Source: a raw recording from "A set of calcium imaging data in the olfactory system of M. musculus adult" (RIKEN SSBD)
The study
In vivo two-photon GCaMP imaging of sensory neurons, their axon terminals in glomeruli, and mitral/tufted cells, comparing activity during nasal airflow (natural breathing, artificial sniffing or continuous flow) and during odors at several dilutions.

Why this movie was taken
It is one trial of a series pairing valeraldehyde or benzaldehyde (1:100) with periodic or continuous airflow; this one is valeraldehyde with periodic airflow, one artificial sniff per 0.6 s. Odor, dilution, airflow and target (mitral/tufted cell dendrites in glomeruli) are inferred; GCaMP variant and genotype are not given. Both panels show the same 509 x 24 µm strip, 0.66 µm per pixel. Top: gray fluorescence, brighter with more calcium, lightly smoothed. Bottom: dF/F against the 47-52 s mean, 4 µm blur: black no change, red +30%, yellow +80%, white +150% or more, blue -25%, cyan -50%. The 207 frames, 0.106 s apart, each average 3 scans and cover 47.0-68.8 s of a 76 s recording. Odor onset at about 54 s is inferred from other trials, not recorded; odor end is unknown. Motion and bleaching are uncorrected, so tissue shifts can mimic signal changes.

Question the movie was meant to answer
Does calcium signal along this strip change with the sniff cycle or around the odor period, and if so where, when and in which direction?

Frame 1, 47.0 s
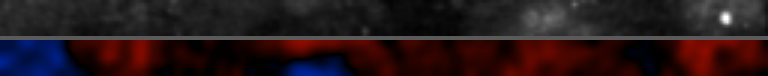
In this strip of olfactory bulb, the labelled structures are probably the apical dendrites of mitral and tufted cells, the bulb's output neurons. From other work, each cell sends its main dendrite into one glomerulus, where axons of sensory neurons sharing one odorant receptor release glutamate onto it. Periglomerular and short-axon cells add inhibition, so an odor can excite some glomeruli and suppress others. Air drawn through the nose delivers odor in pulses and can also drive some sensory neurons mechanically, so output activity may follow the sniff even in clean air. GCaMP reports the resulting calcium, though its slow decay may blur 0.6 s cycles. The trial asks how valeraldehyde changes activity already paced by artificial sniffs.

The tissue is now in the pre-odor period, assuming onset near 54 s. Resting fluorescence is dim and uneven: a diffuse brighter patch is probably dendritic tuft neuropil, and a compact spot about 8 µm across could be a small cell body or a bright process. Calcium signal sits modestly above its baseline mean in several patches and below it in two others. This could reflect a sniff phase, spontaneous activity, or noise and tissue movement, and one frame cannot separate them.

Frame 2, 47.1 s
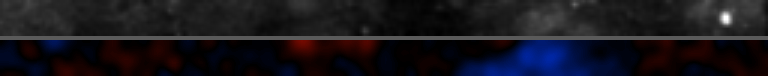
The glomerular strip is still in the presumed pre-odor period, and its apparent activity pattern has rearranged within a single frame. The diffuse patch, probably tuft neuropil, drops from about 10% above its baseline to 10-15% below it and also looks slightly dimmer in raw fluorescence. The two regions that were below baseline are now close to it, and the rise next to the compact bright spot has mostly faded.

Mitral and tufted dendrites could be falling quiet between sniffs. Fast GCaMPs can lose half their signal in about 0.14-0.28 s in fly neurons [PMC10060165], so a drop of some 20 points in 0.1 s is plausible as clearance if the baseline mean itself includes activity. The bright spot keeps its position and nearly its brightness, and a sideways shift of a micrometre would change this smooth patch by only about 1%. That makes tissue movement a weak explanation, although a depth change is harder to exclude. A sniff-locked rhythm would have to recur in the same patch every 0.6 s.

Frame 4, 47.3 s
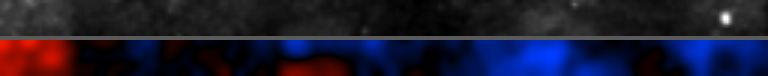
The mitral/tufted dendrites at one end of the strip are probably firing together, most likely within a single glomerulus. Over about 0.2 s, GCaMP signal there climbs in two steps from near baseline to roughly 20% above it, about 30% at its brightest, and raw fluorescence brightens too. The rise fills about 42 µm and stops at a sharp border, as expected if the cells share one glomerulus's sensory input; mouse glomeruli are typically 50-100 µm across, so the strip's end may cut this one. Clean-air sniff drive or a spontaneous burst could cause it, and a rise recurring about 0.6 s later would favor the sniff.

Meanwhile the presumed tuft patch sinks to about a quarter below baseline at its centre, and tissue around the compact spot dips too. This could be inhibition or fading calcium from an earlier burst. Mid-strip, signal falls on one side and rises on the other. These may be two neighboring dendritic populations with opposite timing, because the compact spot holds still and the changes exceed the few percent that a micrometre of sideways movement would produce.

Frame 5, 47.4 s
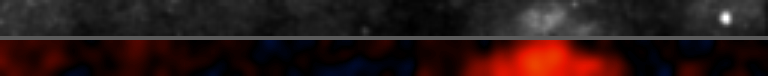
The mitral/tufted tufts in the presumed neuropil patch have probably just fired a synchronous burst. Within one frame their GCaMP signal climbs from about a quarter below its mean to roughly 40% above at the centre, and raw fluorescence brightens too. The rise spans about 80-100 µm, strongest at the centre, consistent with one glomerulus whose dendrites share sensory input. Calcium entry can be this fast, and the compact spot barely changes, so focus shift alone is a weaker explanation.

The earlier dip no longer needs inhibition: the baseline mean probably includes bursts like this one, so the quiet trough between them reads as negative. At the strip's end, signal drops from about 20% to 6%, a fast fall but possible for a quick GCaMP if the true resting level lies below the mean. If both rises are neural, the two glomeruli peak about 0.1 s apart in this cycle, perhaps at different sniff phases. Which one leads is open, because in a repeating 0.6 s cycle a 0.1 s lead is also a 0.5 s lag. Sniff pacing predicts another rise here near 48.0 s.

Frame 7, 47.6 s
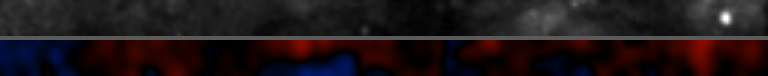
The tufts in the presumed glomerulus are probably between bursts again, as calcium clears and GCaMP releases it. Their signal eases from about 40% above the mean at the centre to about 30%, then falls below 10% over roughly 0.2 s, while the patch dims in raw fluorescence. Because the mean probably includes bursts, this need not be true rest. The small first step followed by a steeper one fits continued calcium entry for about 0.1 s before clearance takes over.

The neuropil around the compact spot brightens as this patch fades, by about 20% across some 55 µm, then partly subsides. The spot itself stays near baseline inside that rise, so it may be an inactive cell or bright material that does not report calcium. This could be another glomerulus peaking about 0.1 s later. The strip's end has sunk slightly below its mean. The mid-strip pair has swapped signs: the side that had dipped now rises with the spot's neuropil, and the other side falls. Two populations active at opposite times in the cycle would do this, and the still spot argues against a shift of the tissue.

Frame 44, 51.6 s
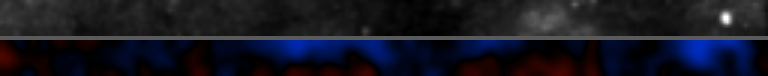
The presumed glomerulus's mitral/tufted tufts are still firing in a sniff-paced rhythm several cycles on, with no lasting shift before the expected odor. In the latest cycle their signal jumps from about a fifth below the mean to roughly 40% above within one frame (51.0 s), then sinks over 0.4 s to about 30% below. By 51.6 s it is climbing again. This fast rise and slow fall fits a calcium burst followed by clearance, with a half-time near 0.15 s, and the 51.0 s peak comes six 0.6 s sniffs after that at 47.4 s.

The order also repeats: the strip's end peaks about 0.2 s before the tufts, though with only 5-10% rises after the first, and neuropil around the inert spot peaks about 0.1 s after them. The mid-strip pair alternates every cycle, one side with the spot's neuropil and the other with the strip's end. Sideways movement at the sniff rate is only about 0.1 µm or less, too little to produce these swings. In a sister trial with continuous airflow none of these regions pulses before odor, so intermittent airflow, rather than heartbeat, drives the rhythm. The drive may be mechanical, but that remains unproven.

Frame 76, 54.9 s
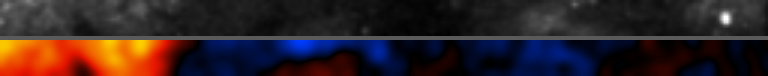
Odor has probably reached the nose, and a glomerulus that took only a small part in the clean-air rhythm now responds strongly. Its mitral/tufted dendrites jump from just below baseline to roughly 70-80% above it in one frame (54.5 s), exceed 130% at the centre by 54.7 s, then fall back to about 50-70%. The response fills about 65-70 µm with sharp edges, dendritic texture brightens in raw fluorescence, and the compact spot holds still, so movement cannot explain it. Its timing fits the inferred onset and valeraldehyde activating its receptor.

The end glomerulus joins about 0.3 s later, reaching 50-70% by 54.9 s. This is near its usual place in the sniff cycle, so it is probably an odor response at the glomerulus's own later phase rather than a late one. It suggests that this glomerulus may follow the others, not lead them.

The spot's neuropil rises early, to about 25% at 54.5 s. The original tufts reach only about half their clean-air peak and then sink. One mid-strip side misses its expected peak and stays 15-20% below baseline. Both losses could be lateral inhibition, which is selective in the mouse bulb, with strong inhibition coming from about 5% of surrounding glomeruli [PMC6367436].

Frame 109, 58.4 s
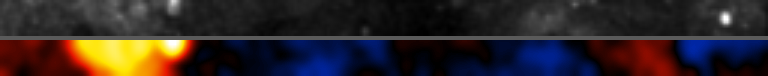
The odor-activated glomerulus is still firing strongly about four seconds after the presumed onset, and its mitral/tufted dendrites now burst with each sniff. Within one cycle their signal falls to about 30-40% above baseline (58.0 s), climbs to 150% or more at the centre by 58.2 s, then declines again. Each sniff probably brings a fresh pulse of valeraldehyde before calcium from the last has cleared.

A compact body about 8 µm wide has emerged at the glomerulus's border, its signal building over the first few sniffs and staying bright even when the dendrites dip. It may be an external tufted cell body, where calcium usually clears more slowly than in fine dendrites.

The end glomerulus's early surge has subsided to peaks of roughly 20-35%, still above its clean-air range. They come about 0.35 s after each burst next door, equivalently 0.25 s before the next. The original tufts missed two bursts after onset, sinking to about a third below the mean, and resumed at 55.8 s at less than half their usual height. The spot's neuropil is also weakened and now peaks together with the tufts instead of after them. One mid-strip side stays below baseline all cycle while the compact spot holds its brightness, which favors neural suppression over bleaching or drift.

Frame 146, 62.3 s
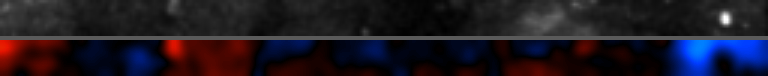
The odor response has ended, and several glomeruli have passed through a post-odor pause. The strongly activated glomerulus fired its last full burst at 60.0 s, reached baseline by 60.8 s, and now sits about 5-10% below it, which may be post-odor suppression or bleaching. Valeraldehyde has probably been turned off. The compact body at its border still holds 20-30% above baseline with little sniff modulation, having decayed with a half-time of about 1.2 s; this fits slow calcium clearance, although continued firing is possible.

As the odor ended, the original tufts fell silent. They sank to nearly half below the mean at the centre, skipped one burst, made a feeble one at 61.3 s, then jumped to about 50% above the mean at 61.8 s. The end glomerulus also lost its peaks and recovered only at 62.2 s, near 23%. Neuropil around the inert spot is still about a third below baseline, without a clear sniff peak since 60.0 s.

The mid-strip side that was suppressed by odor rebounded instead, pulsing at 60.8 and 61.3 s to about twice its clean-air height. Airflow pulses therefore continued, and a general focus change cannot explain the silence. Lingering inhibition, or sensory neurons slow to recover, could.

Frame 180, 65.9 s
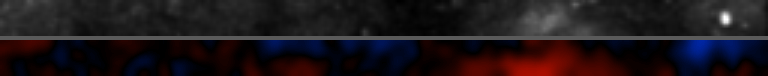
The glomerular network has largely returned to its clean-air rhythm, region by region. The original tufts first overshoot, with bursts from 62.5 to 63.6 s about 40% higher than before the odor, then settle to 55% at the centre by 65.4 s. The neuropil around the inert spot recovers more slowly: a weak peak at 62.6 s stays below baseline, the next at 63.1 s just crosses it, and peaks grow to about 25-30% by 65.5 s. This graded return, out of step with the tufts, weakens bleaching or a focus change as explanations for its silence; fading inhibition or recovering sensory drive fits better.

The original order has also returned: the end glomerulus peaks about 0.2 s before the tufts, and the neuropil around the spot follows them by about 0.1 s. The tuft peak comes 24 sniffs after that at 51.0 s, so pacing held through the odor period. The mid-strip sides again alternate each sniff, as two populations with opposite timing would.

The odor-activated glomerulus stays near baseline, with small sniff-linked swings again visible, which favors brief post-odor suppression over bleaching. The compact body at its border has lost nearly all its excess signal, consistent with slow calcium clearance or waning firing.

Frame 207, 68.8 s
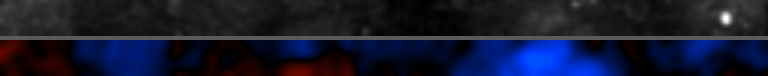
The glomerular network is in its clean-air rhythm at the end of the recording. In the original tufts, mitral/tufted dendrites sink to about a quarter below the mean, jump to nearly 50% above it at the centre in one frame (68.4 s), hold for about 0.1 s, then fall well below the mean by 68.8 s as calcium probably clears. The peak falls five 0.6 s sniffs after that at 65.4 s, and the earlier overshoot has faded to peaks only slightly above those before odor. Neuropil around the inert spot follows about 0.1 s later, near 25%, so its recovery has lasted. The end glomerulus peaks at about 5-20%, which is its ordinary clean-air range.

The odor-activated glomerulus swings only from about 10% below baseline to 5% above. This is nearly the same weak sniff rhythm it had before the odor, with at most a slight deficit left from suppression or bleaching.

The mid-strip sides still alternate within the cycle, and tissue shift at the sniff rate is too small to account for that. Sniff pacing therefore outlasts the odor, whereas the strong valeraldehyde response was transient and mainly local.

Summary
Mitral and tufted dendrites gather sensory input glomerulus by glomerulus, so each glomerulus can follow the sniff or odor in its own way. In presumed clean air (47.0-54.4 s), the original tufts probably fired a burst each 0.6 s sniff, swinging from about a quarter to a third below their mean to 40% above at the centre. The end glomerulus peaked about 0.2 s earlier in the cycle, the neuropil around the inert spot about 0.1 s later, and two mid-strip sides alternated.

At 54.5 s, near the inferred onset of valeraldehyde, a glomerulus with weak clean-air activity responded strongly. It gave ten sniff-spaced bursts of nearly equal strength, the last at 60.0 s, and fell to baseline by about 60.8 s. This abrupt end fits odor removal. Meanwhile the original tufts missed two bursts and then fired at less than half height, and one mid-strip side stayed below baseline.

After the odor, the original tufts stayed nearly silent from about 60.4 to 61.7 s, then overshot. The end glomerulus lost its peaks until 62.2 s, and the spot's neuropil until about 62.6 s, recovering over the next two seconds. The suppressed mid-strip side rebounded at once. By 65.4 s the clean-air order had returned, and it lasted to the end.

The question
Yes, on both counts. Signal changes with the sniff: every region checked has a 0.6 s rhythm, strongest in the original tufts. In a sister trial with continuous airflow this rhythm is absent before odor, so intermittent airflow drives it. Signal also changes around the odor: upward mainly in one glomerulus, from 54.5 to about 60.7 s, reaching 150% or more at its centre, with a smaller rise in the end glomerulus (about 50% on average at 55.1 s, then peaks of 20-35%). It goes down in the original tufts, the spot's neuropil and one mid-strip side during odor, and in the first two again afterward. A repeat trial shows the same responses, pauses and rebound.

Sideways movement at the sniff rate is about 0.1 µm or less and cannot produce these swings; depth changes are less well excluded, but regions changing in opposite directions argue against them. Airflow and odor timing were not recorded, so the causes remain inferred.

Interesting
1. The odor-activated glomerulus follows clean-air sniffs only weakly, by about 5%, yet follows ten odor pulses without clear decline. Its sensory neurons may be weakly mechanosensitive but adapt little to this odor. I am confident of the contrast, less so of the cause. Imaging sensory terminals and dendrites together, with varied airflow and odor concentration, would test this.

2. Valeraldehyde weakens the original tufts' bursts, and their silence deepens just after it ends, while the mid-strip side rebounds. In the continuous-airflow trial the same odor excites those tufts and the spot's neuropil. Their sensory neurons may therefore respond to both odor and airflow, and be left less able to follow the sniff; lateral inhibition is the alternative. My confidence in the pause is high, in its cause low. Imaging the sensory terminals, then local GABA receptor block, would separate these.

3. Glomeruli hold different sniff phases in clean air. The end glomerulus seems to lead the tufts by 0.2 s, but at odor onset it joined about 0.3 s after the strongest glomerulus, at its usual phase, so it may really lag by about 0.4 s. Receptor location, or tufted versus mitral make-up, could set the phase; elsewhere tufted cells lock to the clean-air sniff more often than mitral cells [PMC7378796]. My confidence in the differences is high, in the order moderate. Single isolated sniffs with recorded airflow would settle it.

